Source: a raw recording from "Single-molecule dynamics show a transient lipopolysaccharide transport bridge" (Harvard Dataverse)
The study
The authors film single dye-labelled subunits (LptA, B, C, D or E) of the machine that carries lipopolysaccharide (LPS) from the inner to the outer membrane in bacteria, inferred to be live Escherichia coli. Fast recordings are for tracking; slower ones, like this, for spot lifetimes.

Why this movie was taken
It is one of several recordings of labelled LptB, the cytoplasmic ATPase of the inner-membrane complex, in cells given an inhibitor of LPS synthesis (LpxC; inferred from file names; compound, dose and duration unknown), with untreated controls. Grey is LptB fluorescence; tag and dye are unknown, and cell outlines are not shown. Single-molecule TIRF lights only the cell side next to the coverslip. 150 frames, 0.50 s apart, 0 to 74.8 s, are the start of a 200 s recording; no stimulus during it. The field is a 30.7 µm spot-rich crop, 0.080 µm per pixel, lightly smoothed, static background subtracted, fixed contrast; brightest objects saturate. No bleach or drift correction. Spots may also vanish by bleaching, blinking or leaving the lit zone; some may be dye on the glass. Brightness and spot counts are not comparable between movies.

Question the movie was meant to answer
How long do LptB spots stay visible in place when LPS synthesis is inhibited, and does this differ from untreated cells?

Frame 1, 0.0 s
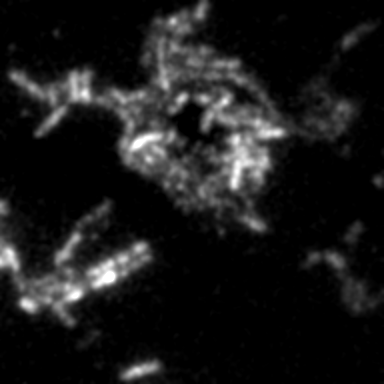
LptB is the motor of the LPS export machine. In earlier work, two LptB subunits sit under LptF and LptG on the cytoplasmic side of the inner membrane and burn ATP to pull LPS from that membrane. LPS then passes through LptC and a periplasmic bridge of LptA to LptD/E, which inserts it into the outer membrane. LptB has no membrane anchor of its own. A complex tied into a bridge should be held nearly still, whereas a free inner-membrane complex should drift and unbound LptB should blur away in the cytoplasm. Inhibiting LpxC blocks the first committed step of LPS synthesis, so the experiment asks whether starving the machine of cargo changes how long LptB stays put.

At the start, labelled LptB is too abundant to resolve as single molecules. It fills rod-shaped cells about 3 µm long, such as the isolated one below the clusters, while the paired rods nearby carry brighter patches along their length, probably several overlapping molecules. Most cells lie in clumps, and their unequal signal may reflect labelling or how closely each touches the glass; the dark centre of the large clump may hold no cells or cells beyond the lit zone. One frame cannot separate bound from moving LptB, nor show an inhibitor effect.

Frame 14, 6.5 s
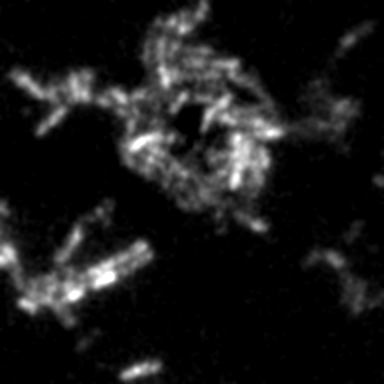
LptB is reshuffling inside cells that stay put. Rods and clumps keep their outlines over these 6.5 s, so changes within a cell are not cell movement. The upper of the paired rods flares near one end around 4 s and at its far end around 5 s, then settles into a more continuous streak by 6.5 s. The two brightest patches, one in the lower rod and one just beyond its end, are still in place. The isolated rod keeps its brightest bead near mid-cell, where it was at the start, and a fainter bead now shows toward one end. A thin rod above the pair brightens at one point around 3 s and has only partly faded by 6.5 s.

This fits a mobile LptB pool, probably inner-membrane complexes diffusing, plus some LptB that stays put. But with so many labels overlapping, a lasting patch could be held molecules or a crowded place whose occupants exchange, and blinking or photon noise could produce some of the flicker. Cells have not clearly dimmed, so bleaching is still modest and single-spot lifetimes cannot yet be read.

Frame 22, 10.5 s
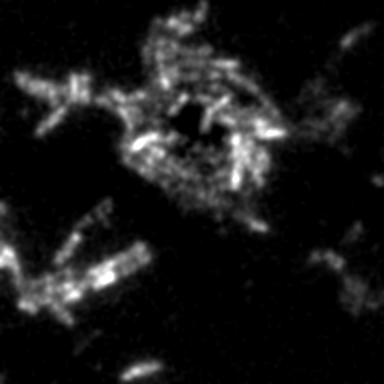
LptB keeps redistributing within each cell, its brightest accumulations outlast the interval, and one whole cell shifts. The outermost cell of the chain projecting from the clump, a clean single rod at 6.5 s, broadens and brightens from about 7 s. By 10.5 s its outer tip has dimmed while signal rises toward its neighbour. The rest of the field holds position, so this is probably a loosely attached cell sliding or tilting on the glass, not LptB moving inside it.

The isolated rod still has its brightest bead near mid-cell, so that site lasts even though smaller beads come and go around it. In the paired rods, the large patch in the lower rod persists, but the one just beyond its end has weakened a little and lost its sharp outline. Within the large clump, a long upright rod keeps strong signal near both ends while its middle looks comparatively weaker by 10 s; these could be polar accumulations or two cells lying end to end.

Mobile LptB complexes moving among more slowly exchanging ones would probably look like this. The lower edge of the clump is slightly dimmer, which may be early bleaching. Patch persistence is still not the lifetime of any one LptB molecule, and says nothing yet about the inhibitor.

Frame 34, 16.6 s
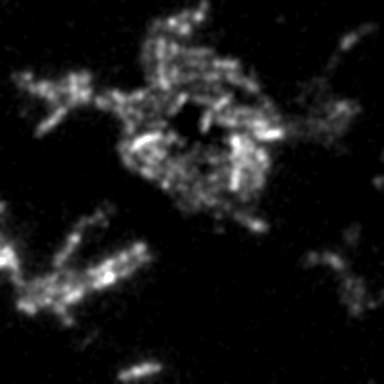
Labelled LptB keeps exchanging along the rods, and more of the bright accumulations are loosening than holding. In the upright rod of the large clump, the weak middle fills in by about 12 to 14 s and the lower end then fades while the upper end stays bright. That weakens my earlier suggestion of stable accumulations at both poles or two separate cells; one rod with LptB shifting along it now seems likelier, though overlapping neighbours could mimic this. The curved rod on the opposite side of the clump, brightest at one end at 10.5 s, is now more evenly lit.

In the paired rods, the large patch has shrunk to a compact bright spot at about the same place. Held complexes could remain there after mobile or bleached neighbours are lost, but it is still probably several molecules.

The outermost cell of the projecting chain has finished shifting: its visible tip now lies about 0.9 µm nearer its neighbour, and its outer part is about half as bright as at the start. That loss is a cell sliding or lifting away from the lit zone, not bleaching. The isolated rod is about as bright as at the start, whereas the paired and thin rods are 12 to 16% dimmer in place, consistent with some bleaching, which would shorten apparent lifetimes regardless of the inhibitor.

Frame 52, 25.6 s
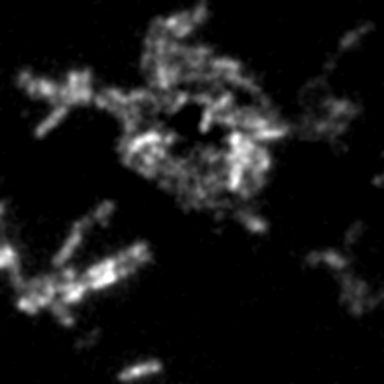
LptB keeps redistributing along cells that hold position, and one new gathering lasts. In the thin rod above the pair, a spot forms about a third of the way along by 19.6 s and stays within about 0.2 µm of that place through 25.6 s. A freely diffusing inner-membrane complex should leave such a spot within a second or so, so slowed or held LptB, or a site that keeps refilling, is likelier there.

In the paired rods, the compact spot seen at 16.6 s becomes part of a broad patch by 25.6 s, partly because the upper rod brightens alongside it. The spot itself keeps its place in the lower rod, so held complexes remain possible, as does exchange among overlapping LptB.

In the clump's upright rod, signal evens out around 24 s, then both ends stand out again. I leaned too far from end accumulations at 16.6 s: both ends recur, perhaps because LptB lingers there, neighbours overlap, or the ends sit closer to the glass.

The curved rod and the rod at the clump's opposite edge have dimmed in place, while the isolated cell beyond the clump's upper side has not, so loss is uneven. Gradual bleaching probably contributes, though LptB leaving the lit zone could too. Crowding still hides most individual lifetimes, so no inhibitor effect can be inferred.

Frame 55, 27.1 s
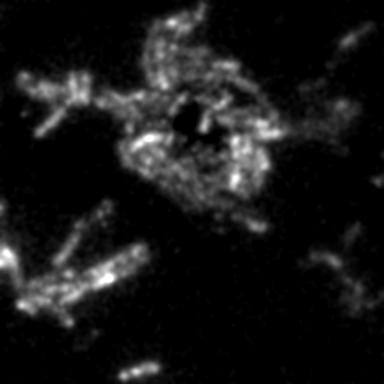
LptB continues to trade places within stationary cells, and part of this reshuffling takes a second or less. In the paired rods, the broad patch contracts to a compact spot by 27.1 s, as the upper rod beside it dims and the spot just beyond the lower rod's end weakens. A patch midway along the upper rod, still distinct at 26.6 s, flattens, while signal at that rod's far end is weaker but still visible. The compact spot lies in about the same region as at 16.6 s, leaving open a few held complexes there or a place LptB repeatedly visits.

In the clump's upright rod, the middle thins by 26.6 s, then the upper end weakens while the lower stays bright. Inner-membrane complexes typically diffuse a few tenths of a micrometre in half a second, enough for such shifts (TatA: about 0.13 µm² per second, PMC4276291).

The isolated rod shows its lasting mid-cell bead plus one bead toward each end. The mid-cell bead recurs in place in every frame I have seen, so it is a real site rather than grain, although the fainter beads may partly be photon noise. Individual lifetimes remain unresolved.

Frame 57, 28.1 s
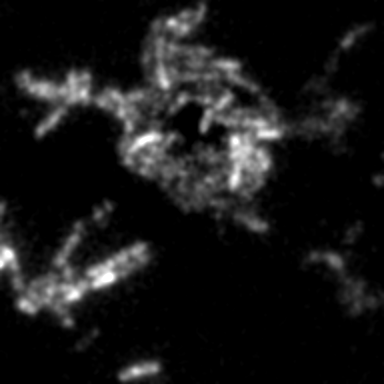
LptB is again reshuffling within cells that hold position, and it returns to regions it seemed to have left a second earlier. In the paired rods, signal spreads from the compact spot along the lower rod by 27.6 s and stays spread at 28.1 s, when the upper rod also brightens again and a distinct patch re-forms midway along it, about where one flattened out at 27.1 s. A few held complexes whose contrast dips through blinking or noise, a region LptB keeps re-entering, or two passing crowds would all fit.

In the clump's upright rod, the upper end and the middle regain strength by 28.1 s beside the still-bright lower end, so both ends recur once more. The isolated rod's outer beads soften into a streak, but its mid-cell bead stays the brightest point. Overall sharpness is no lower at 28.1 s than at 27.1 s, so a focus change is unlikely to explain these shifts. One second is too short to judge bleaching, and single-molecule lifetimes remain hidden.

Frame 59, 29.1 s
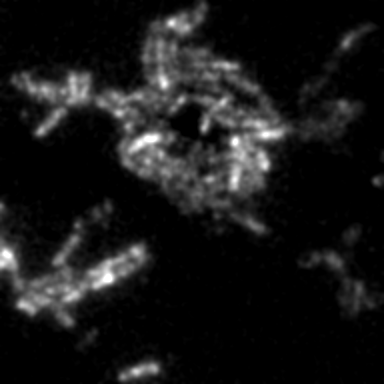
LptB is still redistributing within stationary cells, and the same few regions gather and lose signal again rather than anything new beginning. In the paired rods, the broad patch has narrowed to a compact spot by 28.6 s and stays that way at 29.1 s. The patch midway along the upper rod, distinct at 28.1 s, has already flattened by 28.6 s, whereas the one at that rod's far end is sharper at 28.6 s and still visible at 29.1 s. A gain lost within half a second is within frame-to-frame flicker, so mobile labels briefly overlapping, or noise, explain the midway patch as well as held complexes do; the far-end signal lasts better.

In the clump's upright rod, both ends persist while the middle thins by 29.1 s, supporting a lasting difference along this rod, though not its cause. Signal at the clump edge beside it gathers into a brighter spot only at 29.1 s, too brief to call binding. The interval still yields no single-molecule lifetime or inhibitor effect.

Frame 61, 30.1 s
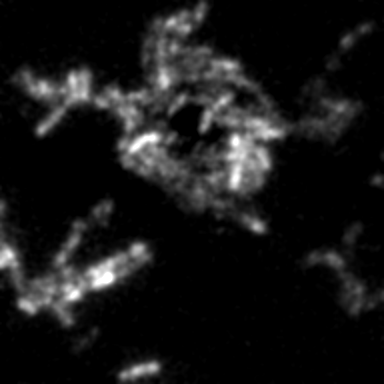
LptB keeps shifting within stationary cells, and one short-lived gathering has already dispersed. The spot at the clump edge beside the upright rod loosens by 29.6 s and is part of a smooth streak at 30.1 s, as expected if mobile labels briefly overlapped, though blinking or noise could do the same. In a small rod projecting from the clump's lower edge, signal spread along the cell at 29.1 s becomes concentrated toward its outer end over both steps, probably LptB drifting there or labels elsewhere going dark.

In the paired rods, the compact spot becomes part of a broad patch again, largely because the upper rod brightens beside it, and the patch at the upper rod's far end strengthens to 30.1 s. That far-end patch has been visible in every recent frame with changing strength, so noise alone is unlikely; a favoured region or a few blinking, held complexes remain possible, but neither gives a molecular lifetime.

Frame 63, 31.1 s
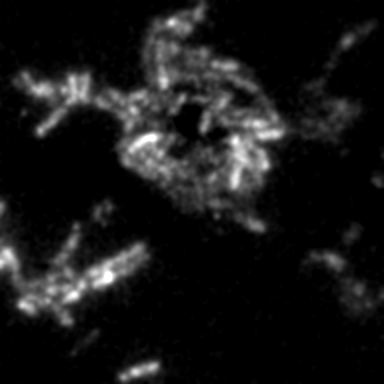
LptB is still redistributing inside stationary cells, and two recent gatherings have loosened within a second. The small rod at the clump's lower edge keeps its outer-end concentration at 30.6 s, but is dimmer and more evenly lit at 31.1 s. I made too much of LptB drifting there at 30.1 s; a brief overlap of mobile labels, blinking or noise is enough. Likewise, the bright end of the upper paired rod blends into a continuous streak.

The paired rods' compact spot narrows again by 30.6 s and stays put, while the patch toward the other end softens, then partly sharpens, so a favoured region or held complexes remain possible there.

In the clump's upright rod, the upper end weakens and signal now runs obliquely toward a neighbour, so overlapping cells probably contribute to its uneven pattern. At the clump's edge above it, two side-by-side streaks become distinct, probably neighbouring cells, though slightly sharper focus may help separate them.

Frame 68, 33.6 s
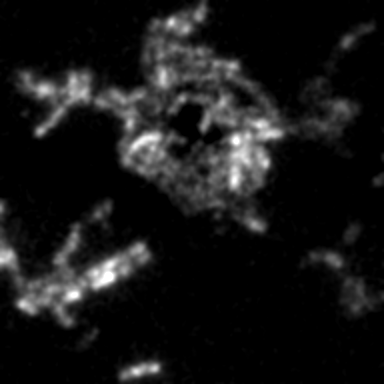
LptB is still exchanging within stationary cells, but one new spot appears and stays. In the lower paired rod, between the bright patch and the far end, a compact spot rises by about 40% within roughly a second around 31.6 s and holds its place through 33.6 s. A passing overlap should have dispersed by then, so LptB was probably captured or slowed there, although a dark label switching on at a held complex would look the same.

The clump's upright rod holds signal more steadily at both ends than in its middle. The upper end regains strength from about 31.6 s and is a compact spot by 32.6 s that lasts through 33.6 s, while the lower end stays bright throughout. The oblique signal I used at 31.1 s as evidence of overlapping cells did not last, so it was weak support, although crowded neighbours could still feed both ends. LptB lingering there, or the ends sitting closer to the glass, remains possible.

A bright cell cut off by the edge of the field, in the cluster that includes the paired rods, dims abruptly around 32 s while its neighbours do not. That is too sudden and local for general bleaching; its LptB may have left the lit zone or several labels may have gone dark.

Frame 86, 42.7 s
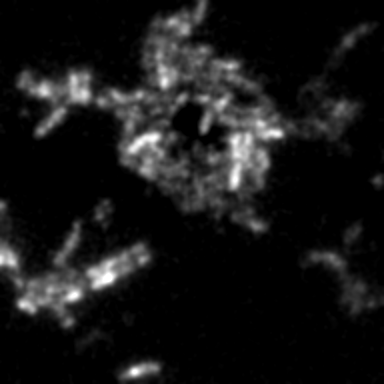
LptB continues to exchange within cells that hold position, and over nine seconds some sites outlast the arrangement around them. In the lower paired rod, the spot that appeared around 31.6 s stays in place throughout, as expected of a held complex or small group. The large patch keeps its region while changing shape, and the spot just beyond that rod's end also persists; both could be held complexes or continually refilled sites.

In the isolated rod, the bead toward one end, brightest near 33 s, drops within about a second near 39.7 s and remains only faintly, while the mid-cell bead brightens by 42.7 s. One or a few labels there probably bleached, unbound or blinked off, which cannot be told apart.

In the clump's upright rod, the compact upper-end spot has dispersed by 35.1 s, brightens again at 38.2 s, and by 42.7 s the top resolves into two parallel streaks, while the lower end stays bright. I overstated the steadiness of the upper end at 33.6 s; a neighbour lying alongside probably supplies part of it, leaving only the lower end as a candidate for slowly exchanging LptB. The small rod at the clump's lower edge has dimmed in place, probably partly from bleaching. None of this gives an inhibitor effect.

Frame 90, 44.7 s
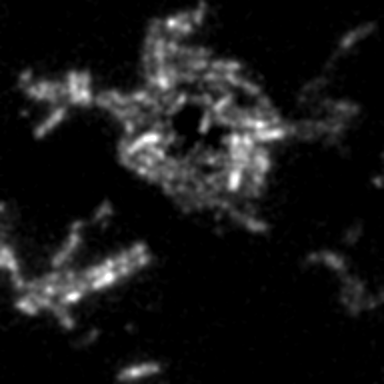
LptB keeps exchanging inside stationary cells, but the interval now separates a passing gathering from longer-lasting ones. In the clump's upright rod, a second bright spot forms mid-cell at 43.7 s and has dispersed by 44.2 s, as expected of mobile complexes briefly overlapping, though blinking could also do it. The lower end stays bright in every frame, strengthening it as a place where LptB lingers or is continually replaced. The two parallel streaks at the top remain recognisable throughout, which supports a neighbouring cell lying alongside.

In the paired rods, the bright patch, the newer spot beside it in the lower rod and the spot just beyond that rod's end all keep their places. The isolated rod's mid-cell bead weakens slightly from 44.2 s but is still its brightest point. Many cells look more finely beaded at 44.7 s without any gain in overall sharpness, so chance overlap of labels and photon noise, rather than new LptB clustering, probably explain that texture. The brightest of these regions still hold too many labels to give a molecular lifetime.

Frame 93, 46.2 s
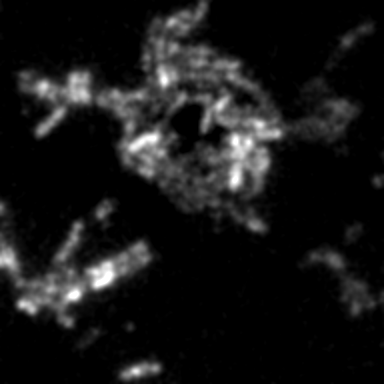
LptB keeps exchanging within stationary cells, and the lasting regions change shape as though labels enter and leave them. In the paired rods, the bright patch is a streak along the lower rod until 45.2 s, then widens across the pair as the upper rod brightens beside it by 45.7 s. Inner-membrane LptB cannot cross between cells. The pair is about 1.6 µm wide, twice the 0.84 µm width of the isolated rod's signal, so it is probably two cells and that broad patch is two independent pools side by side. The spot just beyond its end stays in place.

In the clump's upright rod, the compact lower-end signal lengthens toward mid-cell by 45.7 s and stays so, fitting mobile LptB around a slower or refilled population. The curved rod evens out as its dimmer end brightens. Overall sharpness does not fall across the interval, so these spreads are not simply defocus; bleaching is negligible over 1.5 s, and molecular lifetimes remain hidden.

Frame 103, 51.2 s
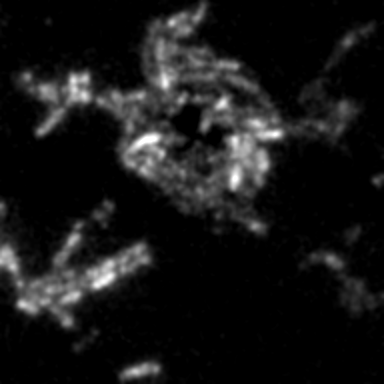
LptB is still exchanging along cells that hold position, and the brightest accumulation in the field loses part of its signal. The patch in the lower paired rod drops around 47.5 s and does not regain its former brightness by 51.2 s, as if several labels bleached, left or went dark together. The drop is understated because the patch was saturated. The smaller spot beside it, present since about 31.6 s, stays.

With the patch weaker, the pair reads as two lengthwise streaks, brighter in the lower rod. They lie about 0.8 µm apart, roughly one cell width, which supports two neighbouring LptB pools rather than the two edges of one cell. The spot just beyond the lower rod's end stays compact until about 50 s, then dims and lengthens, so its occupants probably spread, exchanged or went dark.

In the clump's upright rod, the upper and middle signal weakens by 51.2 s while the lower end stays bright and becomes more isolated, keeping it the best candidate for slowly exchanging or continually replaced LptB. The curved rod stays bright throughout, so dimming is not uniform across cells.

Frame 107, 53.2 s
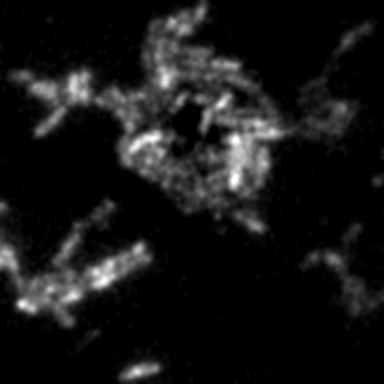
LptB is again exchanging within cells that hold position, and in the clump's upright rod signal returns to the upper end and then the middle. A compact upper-end spot brightens by 51.7 s and persists through 53.2 s, when mid-cell signal fills in toward the still-bright lower end. I made too much of the lower end's isolation at 51.2 s, because the upper end recovers within half a second and stays for several frames. Both ends may therefore hold slower or refilled LptB, although a neighbouring cell could still supply the upper signal.

In the paired rods, the two lengthwise streaks become less distinct at 52.7 and 53.2 s, helped by softer focus at 52.7 s. The overall width of the pair does not change, so this is a change in LptB contrast and focus, not evidence against two neighbouring cells. Signal at the upper rod's far end strengthens. Beside the clump's dark centre, a short rod brightens along its length by 52.7 s, fitting LptB spreading along it, with focus perhaps contributing. The curved rod remains bright, and no molecular lifetime can be read.

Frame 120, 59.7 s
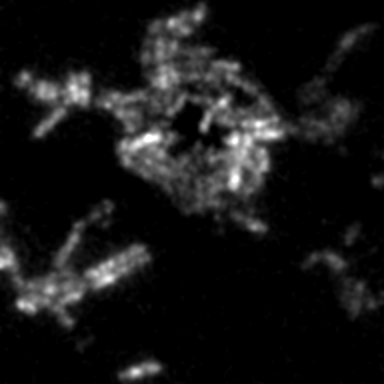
LptB keeps exchanging within cells that hold position, and the two ends of the clump's upright rod now behave differently. The lower end stays compact and bright in every frame, remaining the best candidate for slowly exchanging or continually replaced LptB. The upper end holds through 58.7 s, then loosens into a broader pattern by 59.7 s, so my suggestion that both ends hold a similar slow population is less secure.

In the curved rod, signal spread along the cell ends up concentrated toward the end nearer the clump's centre, probably through LptB redistribution, although uneven bleaching could contribute.

In the paired rods, the patch in the lower rod loses its near side around 59 s, and the spot just beyond that rod's end is faint by 59.7 s. The smaller spot that appeared around 31.6 s stays, so these losses are local rather than a general dimming. The two lengthwise streaks stand clearly apart again by 59.7 s, as expected of two neighbouring cells, and the patch toward the far end has evened out. No molecular lifetime or inhibitor effect emerges.

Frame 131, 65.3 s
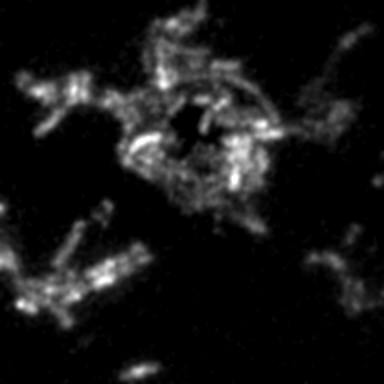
LptB keeps exchanging along stationary cells, and the isolated rod, where labels are least crowded, shows both movement and loss. At 60.7 s a second bead appears about 0.7 µm from the lasting mid-cell bead, and over the next few seconds its signal merges with it, as if a slow group of LptB moved in, although fading and brightening of separate labels could mimic this. The bead toward the rod's other side, in place since about 15 s, vanishes within about a second near 62.8 s and does not return. A step like that suggests only one or a few labels, after more than 40 s at one site, but unbinding and bleaching look alike.

The clump's curved rod, concentrated toward the inner end at 59.7 s, brightens toward the outer end from 60.7 s and forms a continuous bright arc by 65.3 s. That return argues against uneven bleaching, which I had allowed at 59.7 s, and favours LptB moving along the cell, though blinking could contribute.

In the upright rod, the upper end is compact again at 60.7 to 62.2 s, then loosens, while the lower end stays bright throughout. At the upper-left of the clump, a streak with a bright lower end strengthens from about 61 s and persists. The clump's interior below its dark centre dims by 65.3 s, perhaps through bleaching or LptB leaving the lit zone.

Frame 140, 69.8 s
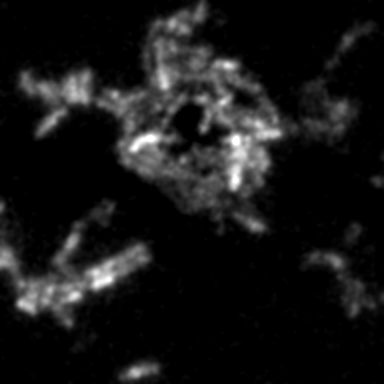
LptB keeps exchanging along stationary cells, and a new gathering forms where little signal stood before. In the thin rod above the paired rods, a spot appears near mid-cell at about 66.8 s and grows through 69.8 s while shifting some 0.5 µm along the cell, as expected of slow LptB complexes collecting or of a small group drifting together. That is slower than a free inner-membrane protein would move.

The upper end of the clump's upright rod has refilled while its lower end never emptied. The upper-end spot is compact again by 66.3 s and is bright at 69.8 s, in about the same place as before. This recurrence fits a region where mobile complexes slow down or are repeatedly replaced, although a crowded neighbour could still contribute. The curved rod keeps its bright arc.

In the paired rods, the near side of the lower rod's patch, lost around 59 s, brightens again by 69.8 s, so that loss was not permanent bleaching. The smaller spot between patch and far end still holds its place. Along the clump's upper-right edge, a thin continuous arc looks patchy by 69.8 s with one bright spot; focus is softer in that frame, so the patchiness need not be new clustering. Most single-molecule lifetimes remain unresolved.

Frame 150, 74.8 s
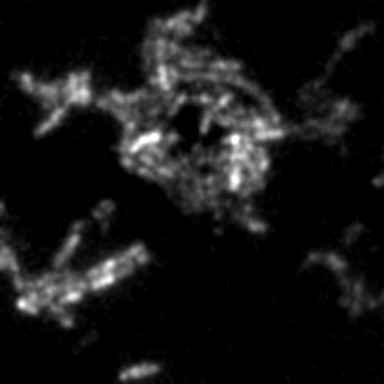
LptB keeps exchanging along stationary cells, and one long-held spot is lost. In the lower paired rod, the spot that appeared around 31.6 s disappears at about 70.3 s and stays absent through 74.8 s, having been visible in place for about 39 s. That is the clearest single-site dwell in this movie, but bleaching could have ended it, and it may have been more than one LptB. In the thin rod, the new spot peaks around 71 s, stays within about 0.2 µm, and is fading by 74.8 s.

The clump's upright rod still pairs lasting ends with a changeable middle. The middle fills and the upper end broadens around 70.8 s, but focus is softest then, so this proves little. The upper end is compact again by 73.3 s and the middle thins by 74.8 s, while the lower end stays bright throughout. The curved rod's inner end dims at 70.3 to 70.8 s, partly from the same focus dip, and is evenly bright again from 71.3 s. At the clump's upper-right edge, a bright spot disperses within half a second and the arc becomes continuous as focus returns.

Over 75 s, bright regions persist while their contents rearrange. That suggests mixed LptB mobility, with a few traceable dwells of about 40 s, but no lifetime distribution and no inhibitor effect without untreated cells.

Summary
LptB is the cytoplasmic ATPase that powers LPS extraction from the inner membrane. In earlier work, LptC and LptA bridge it to LptD/E in the outer membrane. Bridged complexes should stay nearly still, and unbridged ones should drift.

At 0.0 s, labelled LptB fills most cells too densely to resolve single molecules. Over 74.8 s nearly all cells hold position; the exception is the outermost cell of the chain beside the clump, which slides or lifts between about 7 and 17 s. Inside the cells LptB rearranges, sometimes within half a second. The clump's upright rod keeps a bright lower end while its upper end and middle weaken and refill (33.6, 51.2, 74.8 s). The curved rod loses and regains signal at its outer end (59.7 to 65.3 s). The paired rods are probably two cells, because together they are 1.6 µm wide and a single rod is 0.84 µm. Their brightest patch drops around 47.5 s. Signal in cells falls by about 10% overall and about 25% in the isolated rod, probably partly from bleaching. A mixture of mobile LptB and slower or continually replaced LptB fits best, though blinking, photon noise, brief focus dips (70.3 to 70.8 s) and overlap contribute.

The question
This movie does not answer the question. Its brightest regions last throughout, but each probably holds several LptB molecules that may be replaced. Where labels are sparser, a few dwells can be followed: a spot in the lower paired rod appears around 31.6 s and vanishes at 70.3 s, and an end bead of the isolated rod, present from about 15 s, vanishes near 62.8 s. These are dwells of about 40 s or more, but bleaching may have ended them and single occupancy is unproven. Two untreated recordings from the same day show LptB as more distinct, flickering spots: local signal fluctuates by about 27 to 29%, against 9 to 12% here and in two other treated recordings. The fluctuations fade at a similar pace in both, roughly halving over 2 s. Labelling, illumination and bleaching are not matched, so no lifetime difference can be claimed. Sparser labelling, matched controls and bleaching correction would be needed.

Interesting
First, treated LptB looks smoother than untreated LptB. Fewer held complexes could cause this: blocking LpxC is known to deplete LptA and LptD, suggesting that the machine comes apart (PMC8727689). Denser labelling would look the same. Confidence is low; counting spots at equal label density would test it.

Second, some LptB sites persist and then end in a step (31.6 to 70.3 s; 62.8 s), while a spot in the thin rod gathers and shifts only about 0.5 µm in 3 s (66.8 to 69.8 s). I am fairly confident that these sites are real, less so that they are bridges. Repeating at lower light, and in cells lacking LptA, would separate bleaching from release.

Third, LptB signal persists or recurs at the upright rod's ends. In other work new LPS enters along the cell cylinder and at the division site but not at old poles (PMC11898776), so bright ends would not mark active export sites. Overlapping neighbours or closer contact with the glass could explain them; confidence is low. Isolated cells with a membrane marker would test it.

